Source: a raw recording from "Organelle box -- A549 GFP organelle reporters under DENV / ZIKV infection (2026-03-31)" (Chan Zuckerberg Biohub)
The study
Live A549 human lung adenocarcinoma cells, each well carrying one GFP-tagged organelle marker, were imaged in 3D every 6 h on a spinning-disk confocal, in two uninfected wells, one Dengue-infected well and one Zika-infected well. With this marker there are 9 Dengue fields, 9 Zika fields and 17 uninfected fields. Fields of one well may overlap and are not independent replicates.

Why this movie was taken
It is one field of the Dengue well (C2), from a collection made to compare organelles across conditions; it was not chosen for what it shows. Left: GFP-tagged TOMM20, marking the mitochondrial outer membrane, as a maximum projection that may not span the whole cell depth (gamma 0.7, fixed contrast; the brightest parts can saturate). Right: label-free phase, one plane. Scale 0.352 µm per pixel. Only 4 frames, at 0, 6, 12 and 18 h after the first; filming began a few hours after virus was added, dose not given. No channel reports which cells are infected. Cells can move, divide or detach unseen between frames. Bleaching, drift and focus are uncorrected.

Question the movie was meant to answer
Do the mitochondrial network and the cells' shape, number or attachment change over 18 h in the Dengue well, and if so, how and when?

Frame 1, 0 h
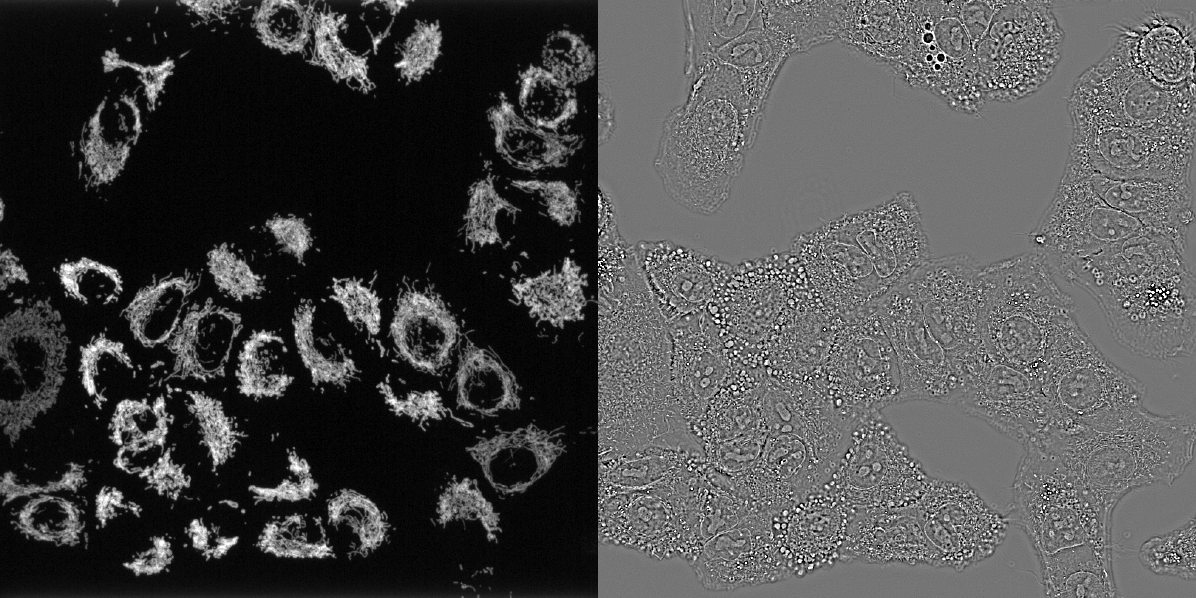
These A549 lung epithelial cells carry their mitochondria as tubular networks, outlined here by TOMM20, a receptor of the outer-membrane complex that imports proteins. Mitofusin-driven fusion and DRP1-driven fission normally balance tubule length, while motors on microtubules position the network. Dengue replicates on ER membranes, which contact mitochondria. In other work, it has been reported both to elongate mitochondria by restraining DRP1 (reviewed in PMC6963221) and to impair fusion by cleaving mitofusins, including in A549 cells (PMC4696832), so either direction is plausible here.

At this first time point the cells look mostly healthy: they are flat, attached and joined into islands with bare substrate between them, and their nuclei show clear nucleoli. Their mitochondria gather around the nucleus, as full rings in some cells and one-sided crescents in others. Some cells have long, separate filaments, and others have denser, shorter tubules with a few isolated pieces, so network shape already varies from cell to cell. One large cell, cut by the border of the field, has a much weaker TOMM20 signal, probably from lower tag expression. Its network surrounds two mitochondria-free spaces, so it may already hold two nuclei or be two overlapping cells.

Several cells contain many refractile granules, possibly vesicles or lipid droplets. One cell in the neighbouring group has rounded up on retraction fibres, shows no nuclear outline and holds short, scattered mitochondria, so it is probably in mitosis. Neither feature identifies infection. With virus added only hours ago, this is an early reference state, not a proven uninfected baseline.

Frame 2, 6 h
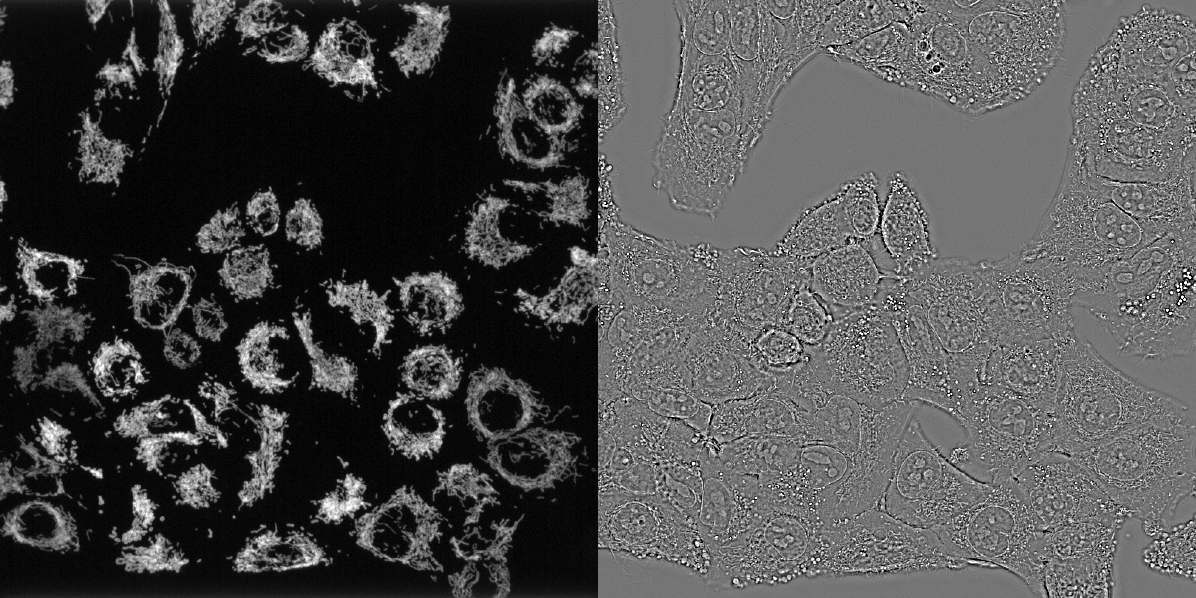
The cells are still proliferating and spreading, so the population looks like a growing epithelium rather than one being killed. Two small, compact cells now sit side by side within the island, each with a small, dim mitochondrial network of similar brightness. They are probably sisters from a recent division that split one network between them. A cluster of small cells at the island's free edge, where fewer, broader cells lay before, suggests further divisions, though retraction could also explain the cleft there. The weakly labelled large cell has given way to at least two dim networks, consistent with daughters inheriting low tag expression, or with two overlapping cells moving apart.

Spreading cells have filled most of the gap inside the island and joined it to the neighbouring group, so the cells now cover roughly four fifths of the field, up from about three quarters. Where the rounded cell stood there, flat cells with adjacent nuclei now lie, which favours a completed division.

Mitochondria remain tubular and perinuclear, with no shared shift toward fragments or elongation; one cell sends out unusually long filaments. The large refractile granules are less prominent, perhaps through lipid or vesicle turnover, though a different focal plane could do the same.

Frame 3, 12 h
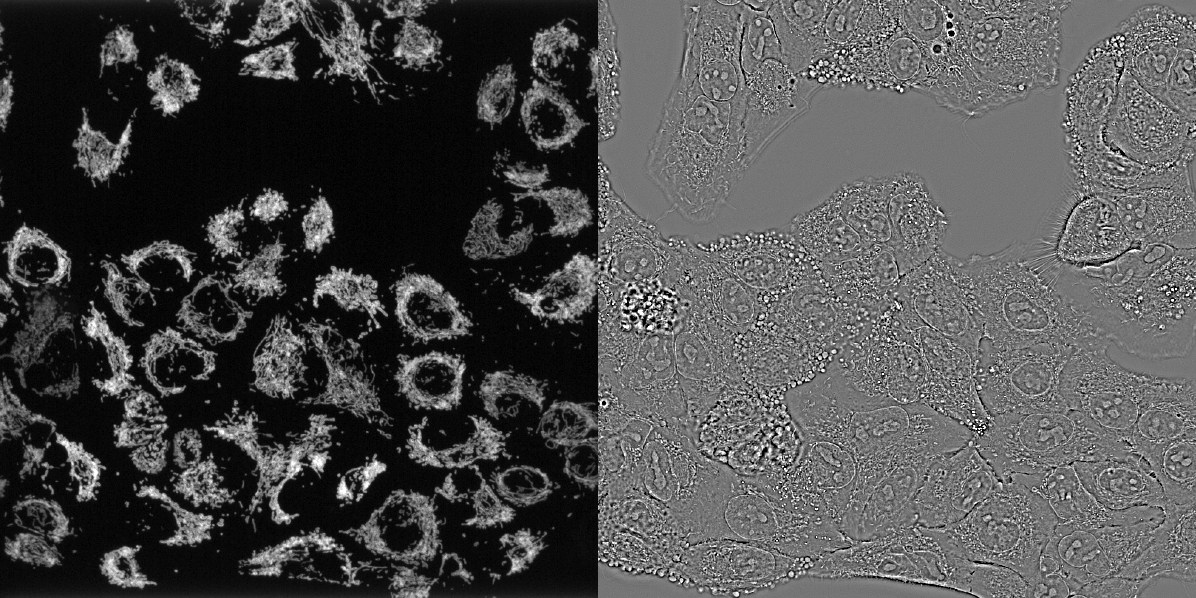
The population is still growing and re-spreading, and at least one cell is caught in mitosis. The presumed sisters from 6 h appear to have flattened and enlarged, and their matching networks have opened into a ring and a crescent around each nucleus, which supports recent division. The free-edge cluster has closed its cleft, and cells have filled the small gap lower in the island.

Beside the open space, one cell has drawn up on radiating retraction fibres. Its nuclear outline and nucleoli are gone, and short, dense bars, probably condensed chromosomes, lie in a zone that its mitochondria now skirt as a C. This fits early mitosis, when cells round by actomyosin contraction (PMC5668354), rather than failing adhesion. Its mitochondria are still filamentous.

Two cells look thick and coarsely textured in phase. One contains a compact network crossed by two parallel mitochondria-free bands, possibly separating chromosomes in anaphase, though degeneration could also rearrange mitochondria. The other lies over intact nuclei, with hazy signal from above the weakly labelled lineage, and may be rounding or dying. Neither is proof of Dengue damage.

Refractile granules again crowd several cell margins, so their decline at 6 h was not lasting. Most mitochondria remain tubular, with long filaments in some cells and shorter pieces in others, and no shared shift.

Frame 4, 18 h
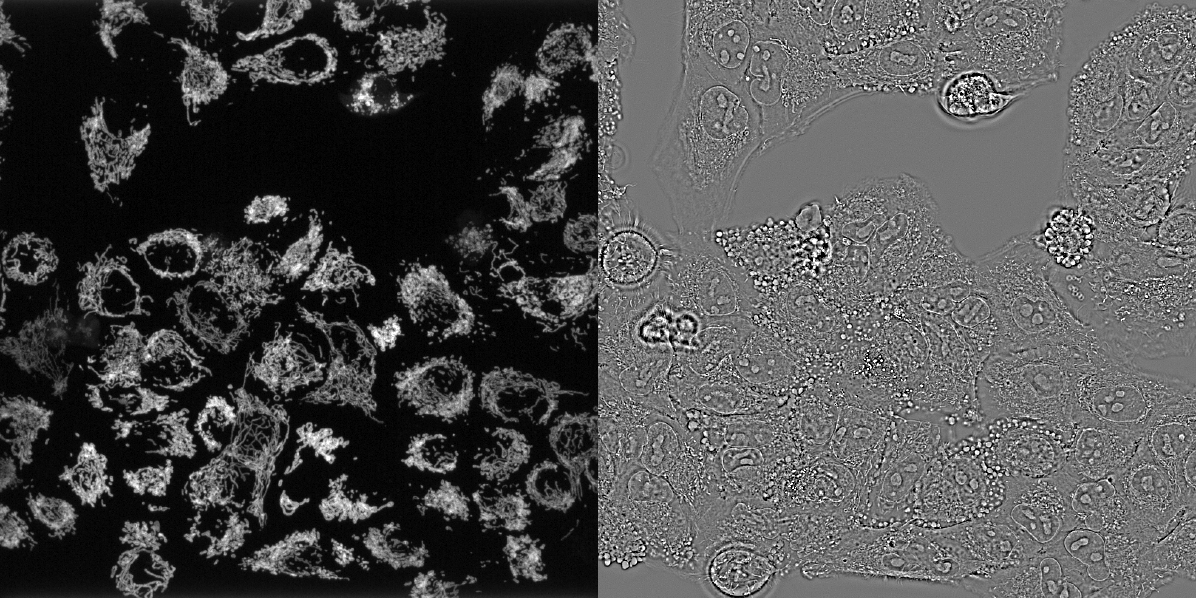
Cell loss now appears alongside continued growth. The coarse cell over the weakly labelled lineage has shrunk into a few refractile lobes with only hazy TOMM20, so dying is now likelier than mitosis. Two more cells look rounded and lumpy at the island edges. One, still tethered, has bright, clumped mitochondria. The other is ringed with blebs and holds only faint TOMM20 dots, beside where a cell was in mitosis at 12 h; it may be that cell dying, but two compact networks nearby could instead be daughters. A granule-packed cell at the free edge keeps an intact ring of mitochondria around its nucleus, while a coarse lump against it gives only hazy signal and may be another dying cell. Apoptosis or detachment could explain these, but nothing shows that Dengue caused them.

The suspected anaphase cell has given way to flat cells with separate tubular networks, favouring division over degeneration. Two other rounded cells have smooth outlines, no clear nucleus and rings of filamentous mitochondria, and are probably in early mitosis.

Mitochondria diverge without a common shift: one cell spreads long, looping tubules while neighbours hold compact, thicker clumps. Most networks stay tubular, so the clearest late change is scattered rounding and probable death, not field-wide fragmentation or elongation.

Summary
These A549 cells kept growing for 18 h while the mitochondria in most of them stayed tubular and perinuclear. Fusion, fission and transport along microtubules normally set this layout, and the movie shows only the outcome every 6 h.

At 0 h, attached islands with gaps held ring- and crescent-shaped networks of varied texture, and one rounded cell was probably in mitosis. By 6 h, paired small cells with matching networks suggested recent division, and spreading cells had filled most of the internal gap. By 12 h, the presumed daughters had flattened and their networks had opened. Two cells were coarse, and a cell at the open space had drawn up on retraction fibres with chromosome-like bars and no nucleus, so it was probably in mitosis.

By 18 h, one coarse cell had been replaced by flat cells, favouring division, while the other had shrunk into refractile lobes, favouring death. Lumpy rounded cells appeared at two island edges, and two smooth rounded cells were probably in early mitosis. A granule-packed cell kept its ring of mitochondria.

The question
The movie answers this partly. The mitochondrial networks show no shared fragmentation or elongation: unbranched tubule stretches average about 2.2 µm at every time point, within the range of three uninfected fields (2.1 to 2.3 µm), although one clearly dying cell measures shorter. This measure could miss a change in a few cells or within dense clumps. Cell number appears to rise, from roughly 40 visible networks to roughly 60, though migration into the field could contribute. Cells cover about 73% of the field at 0 h, 83% at 6 h and 87% at 18 h, so most spreading came early; the uninfected fields also filled in. The islands stay largely attached, and the large open space narrows but persists. Probable death or loosening of a few cells at 18 h is the main adverse change. A shrunken refractile cell with hazy TOMM20 also appears in an uninfected field at 18 h, so such deaths are not specific to Dengue, and too few fields were compared to judge whether they are commoner here. No marker shows which cells are infected, and slow infection could still act later.

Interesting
1. Neighbouring cells carry opposite networks at 18 h: one has long, looping tubules beside others with compact clumps. Uninfected cells also vary in this way, so cell-cycle stage, stress or thickness may explain it, though infection of only some cells remains possible. I am confident of the difference, not its cause. Staining for Dengue NS3 or double-stranded RNA and a cell-cycle marker, with full-depth measurement of tubule length, would separate these.

2. A probable mitotic cell at 12 h is followed by a blebbed cell with faint TOMM20 dots at nearly the same place. It may have died during or after division, or the dying cell may be a different one. My confidence in mitosis is high, but low in the link. Imaging every 10 minutes with a chromatin dye, caspase-3/7 and membrane-integrity dyes would test this.

3. Refractile granules fall from about 10 to 6 per 1000 µm² of cells at 6 h, then return to about 8 at 12 h and 11 at 18 h, leaving out the rounded and coarse cells. Lipid droplets are plausible, and Dengue is known to deplete them by autophagy in other work (PMC3185800), but granule density also drifts in uninfected fields, so vesicles, focus or normal turnover could explain this. My confidence is low. BODIPY and lysosomal dyes with phase z-stacks, in infected and uninfected wells, would help.

